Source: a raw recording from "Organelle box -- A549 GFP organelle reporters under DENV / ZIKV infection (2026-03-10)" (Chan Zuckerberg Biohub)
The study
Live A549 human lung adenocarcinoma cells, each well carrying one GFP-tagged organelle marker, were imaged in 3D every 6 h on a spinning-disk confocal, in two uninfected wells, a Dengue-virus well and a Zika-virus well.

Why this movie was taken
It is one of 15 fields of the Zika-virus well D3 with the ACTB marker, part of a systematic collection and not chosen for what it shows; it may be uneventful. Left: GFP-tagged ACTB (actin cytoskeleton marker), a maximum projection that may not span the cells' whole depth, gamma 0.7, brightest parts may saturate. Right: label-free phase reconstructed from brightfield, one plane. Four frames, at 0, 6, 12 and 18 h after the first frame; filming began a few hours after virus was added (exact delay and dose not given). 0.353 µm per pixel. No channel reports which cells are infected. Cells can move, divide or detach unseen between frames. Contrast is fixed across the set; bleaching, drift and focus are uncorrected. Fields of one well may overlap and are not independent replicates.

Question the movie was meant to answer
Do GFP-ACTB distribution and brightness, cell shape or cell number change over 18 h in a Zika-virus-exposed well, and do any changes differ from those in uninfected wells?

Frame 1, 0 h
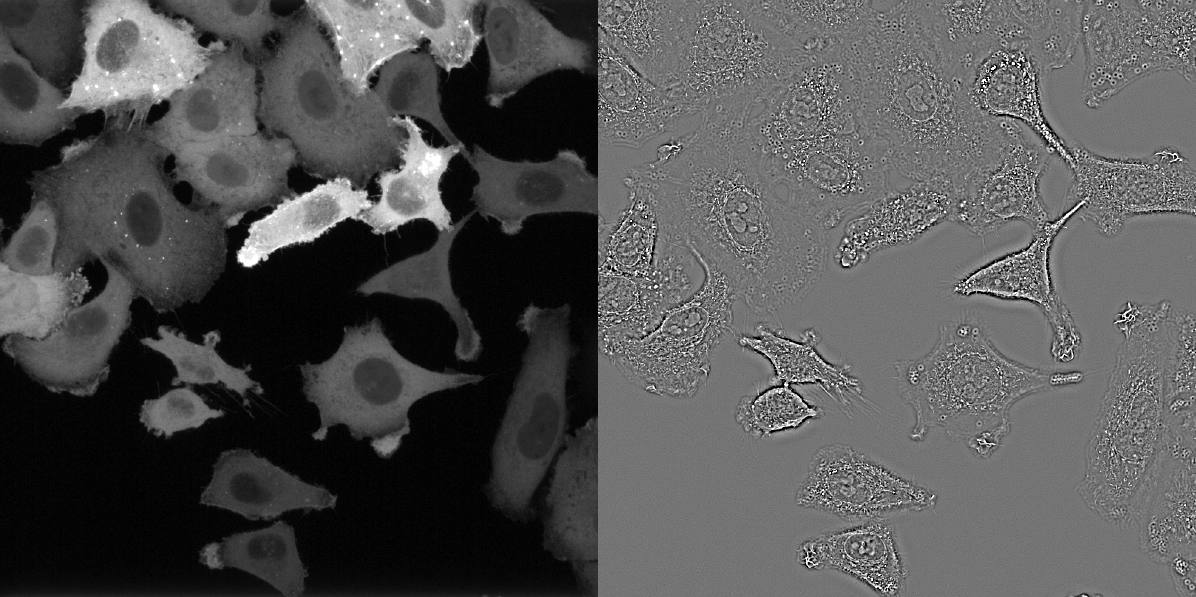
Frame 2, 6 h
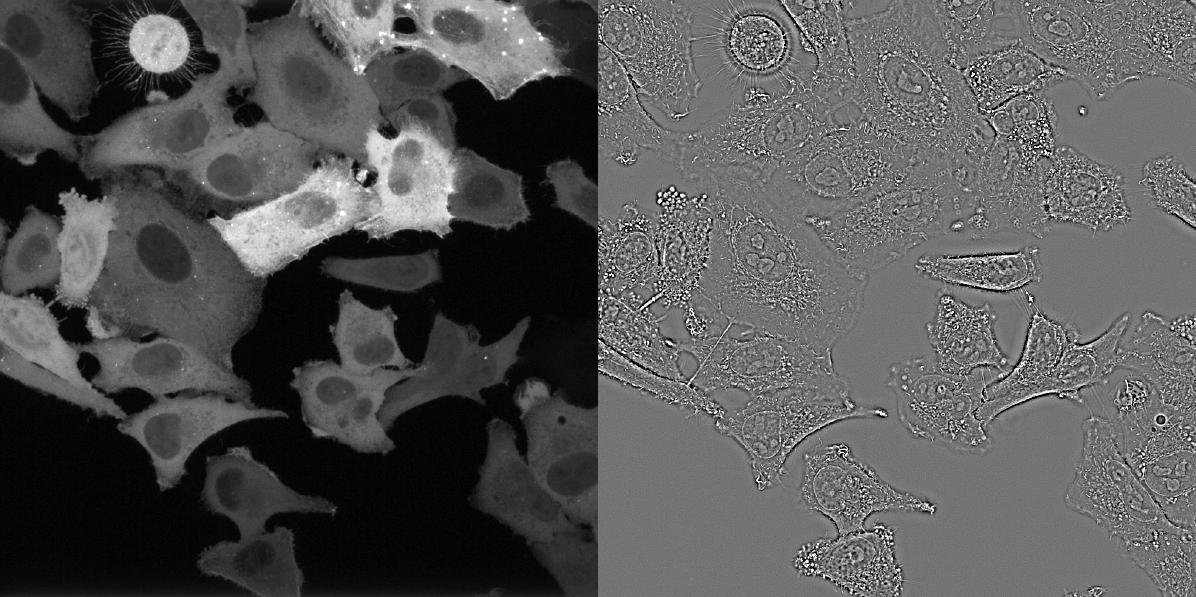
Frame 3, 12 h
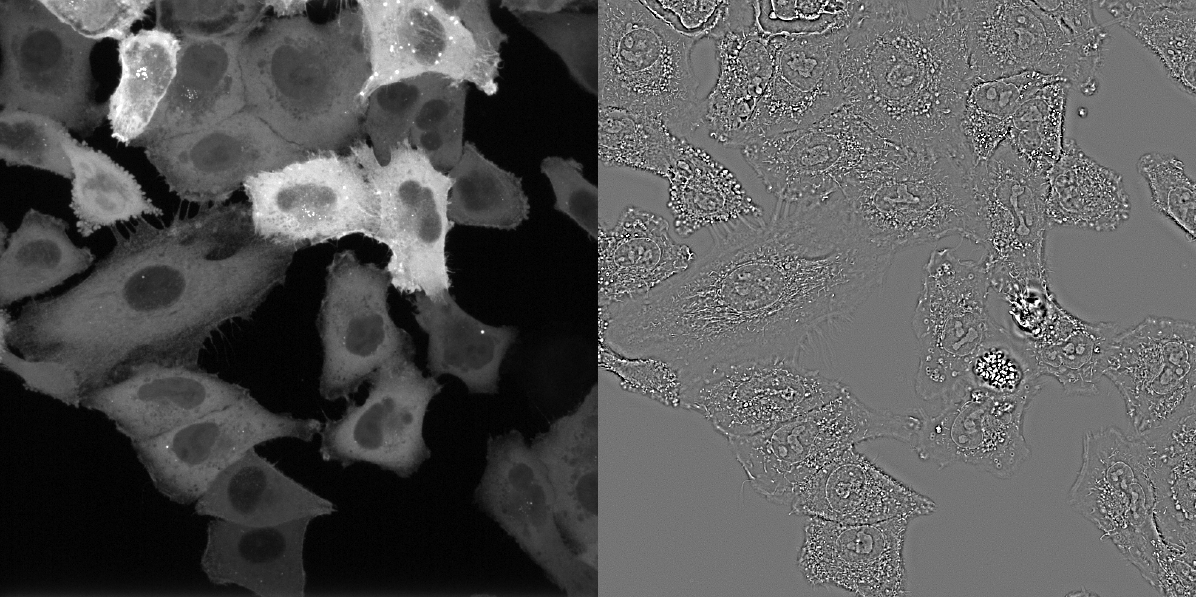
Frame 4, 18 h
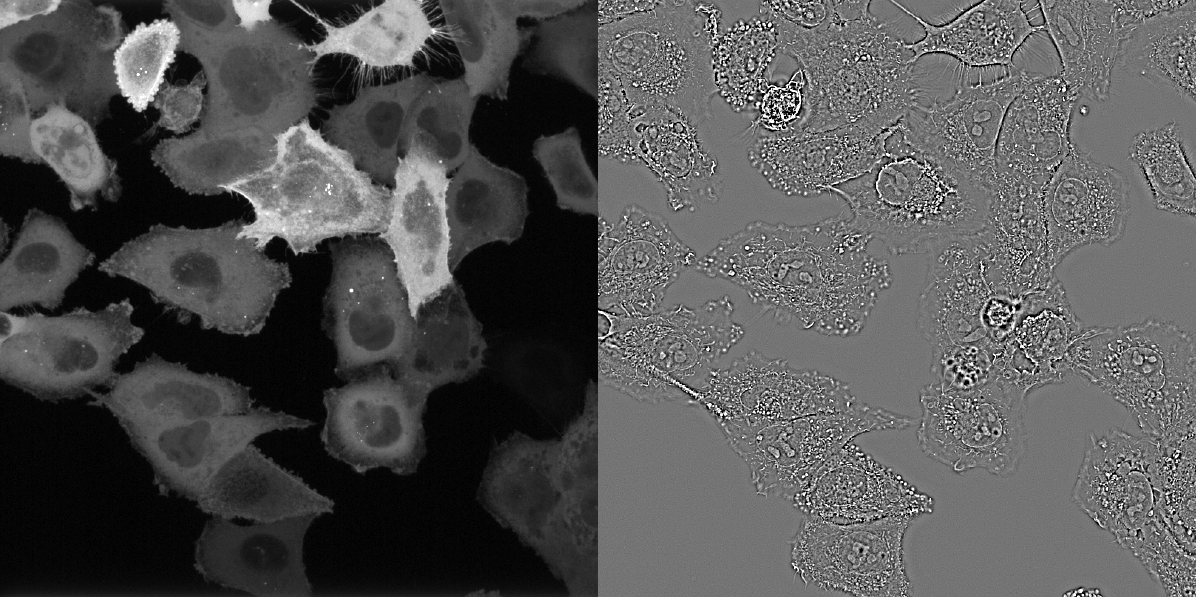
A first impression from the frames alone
Nuclei become lobed, notched or kidney-shaped around granular cytoplasm, beyond the uninfected rate. Seen: nuclei are nearly all smooth ovals at 0 h, and about half of those outlined are indented at 12 and 18 h, in bright and dim cells alike, so GFP-ACTB level does not explain it. By the earlier crude outline, the uninfected fields stayed at about a fifth to a quarter. Known from other work: Zika replication membranes gather beside the nucleus near the microtubule-organising centre. Inference: a juxtanuclear compartment, or the microtubule/vimentin cage around it, may press on the nucleus. Cancer-cell lobing, division errors and crowding are competing causes, and no infection marker exists.

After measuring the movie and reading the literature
More lobed nuclei in two Zika-well fields
In two of three fields from one Zika-exposed well, 30 of 75 scored nuclei in human lung cells were notched or lobed at 12–18 h, against 21 of 98 in three uninfected fields; Zika is already reported to dent nuclei, but nothing here shows which cells are infected.

What could not be tested comes first. No channel marks infection, the three Zika fields share one well, the Dengue fields were not opened, and nothing stains what fills a notch. The cause of nuclear lobing is therefore untested here.

GFP-actin is mostly excluded from the nucleus, so each nucleus shows as a dark hole. In the main Zika field most start as smooth ovals, and later a good share are notched, bean-shaped or lobed. I segmented nuclei in three Zika and three uninfected fields, shuffled the crops and scored them. Lobed nuclei in the main field were 3/15 at 0 h, 7/19 at 12 h and 6/14 at 18 h, short of the 'about half' reported. ZIKV_2 went from 3/20 to 17/42. ZIKV_12 did not rise: 5/12, then 5/22. Pooled late counts were 35/97 in Zika and 21/98 in uninfected fields, after a similar start (11/47 and 6/33).

The support is limited. Between fields, the late gap depends on a near tie (0.227 against 0.222), p is 0.10, and the change from 0 h does not separate. Neither late time is significant alone by eye. Scoring was by one observer who had seen the fields.

Could the imaging have made it? The GFP picture is a maximum projection: cytoplasm above a nucleus can blur or fill its edge, and two overlapping nuclei can look like one lobed nucleus. This applies to all wells, but Zika nuclei had lower contrast, rougher outlines even when scored smooth, and more unscorable crops (30 against 9). That probably inflates the solidity gap. It does not explain the deep lobes seen at full zoom. Crowding and GFP level do not account for the counts. The claimed granular cytoplasm in notches is barely different.

Of four nuclei followed by position in the main field, one became clearly lobed, with solidity falling from 0.97 to 0.83. In ZIKV_2 an oval nucleus at 6 h appears as several lobed pieces at 12 h, which may be a failed division in the unseen gap.

The compartment reading has a direct precedent. PMC8699624 says that beside the Zika viroplasm the nucleus is 'typically distorted into a concave bean-like shape', with viroplasms maturing between 12 and 24 h. In A549 cells, viral vesicles gather on one side of the nucleus (PMC13288479). The dataset's record reports nothing on nuclear shape.

I keep a modest claim: more irregular nuclei in two of three fields of one Zika well. A dent by the viral compartment is the likeliest cause, at about even odds, and it is already published. Whether multi-lobed nuclei are an extreme dent or a product of faulty division is open.

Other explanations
1. Division errors, failed cytokinesis or mitotic slippage, virus-related or not (about 22%). For: in ZIKV_2 an oval nucleus at 6 h is in several lobed pieces at 12 h; Zika causes spindle and centrosome defects (PMC5303270, abstract only). Against: some nuclei are kidney-shaped and unfragmented, and the top-centre nucleus changes over two intervals. Divisions can be missed in 6 h gaps, so this is not excluded even there.
2. Well or field difference unrelated to virus, including A549 heterogeneity and sampling (about 22%). For: one Zika well, field-level p=0.10 with a near tie, ZIKV_12 already at 5/12 at 0 h, lobed nuclei in uninfected fields (6/33 at 0 h, 21/98 late). Against: the pooled rates start close (11/47 vs 6/33).
3. Outline, focus or projection artefact as the main cause (about 4%, though it probably inflates the solidity gap). For: nuclei scored smooth also have lower solidity in Zika late (0.940 vs 0.954); the nucleus/cytoplasm contrast is lower (0.615 vs 0.586); 30 late Zika crops were unscorable against 9 uninfected. Against: deep lobes are plain at full zoom.
4. Crowding (about 2%). Against: two uninfected fields reach 69–72% coverage at 18 h with 20–24% lobed, the main field 63% with 43%. For: ZIKV_2, which shows it, is the most crowded Zika field (76%), and ZIKV_12, which does not, the least (53%).

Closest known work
Nearest: PMC8699624 (opened, keyword passages). Zika-infected SNB-19 cells, fixed and stained: 'the nucleus is typically distorted into a concave bean-like shape adjacent to the viroplasm', with a mature viroplasm in 23% of infected cells at 12 h and 79% at 24 h; DENV-2 is said to form similar structures, apparently more slowly. Its Figure 1 is cited there for this; I could not see the figure. Same: virus, rough timing, nuclear notch. Left as new: only the setting (live A549, no viral stain) and some deeply multi-lobed nuclei of unknown origin.
PMC13288479 (opened, passages): A549 with Zika or West Nile virus; viral vesicles gather on one side of the nucleus at the MTOC in a vimentin cage. Same cell line; my search inside it for nuclear-shape words gave no match.
PMC13517270 (opened, passages): Zika NS3 builds a similar compartment beside the nucleus; no nuclear-shape measurement in the passages read.
PMC10754076 and PMC10766649 (opened by keyword): perinuclear compartments, and SUN2 in cytoskeletal rearrangement; no nuclear-shape result found.
PMC8435300 (opened, passages): EM of Zika factories; no nuclear shape in the passages read.
PMC5303270 (abstract only): Zika causes extra centriolar foci and spindle mispositioning.
PMC3447744 (abstract only): cytomegalovirus makes kidney-shaped nuclei around its assembly compartment, a parallel.

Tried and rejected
Crowding (covered area) and GFP level were compared and do not account for the difference. Phase granularity in notches was only slightly higher in Zika (1.15 vs 1.04), and GFP there was 0.91 vs 0.83 of surroundings, with no test run. Using every automatic outline without hand curation gives the same late direction (median solidity 0.920 vs 0.948), but fields then already differ at 0 h in the fraction below 0.90 (25% vs 12%); that set includes non-nuclei. Solidity follows the eye score: median 0.897 for L, 0.952 for S, though the scorer saw the outlines, so the two are not fully independent. Median outlined area rose in Zika (143 to 180 µm²) more than in uninfected (160 to 165 µm²), so spreading or looser outlines may contribute. The tracked top-centre nucleus has an uneven area (178, 196, 345, 285 µm²), so its later outlines are approximate. 'About half' was not reproduced. An earlier wording of mine, that the fields 'separate completely', is withdrawn: the margin is a near tie.

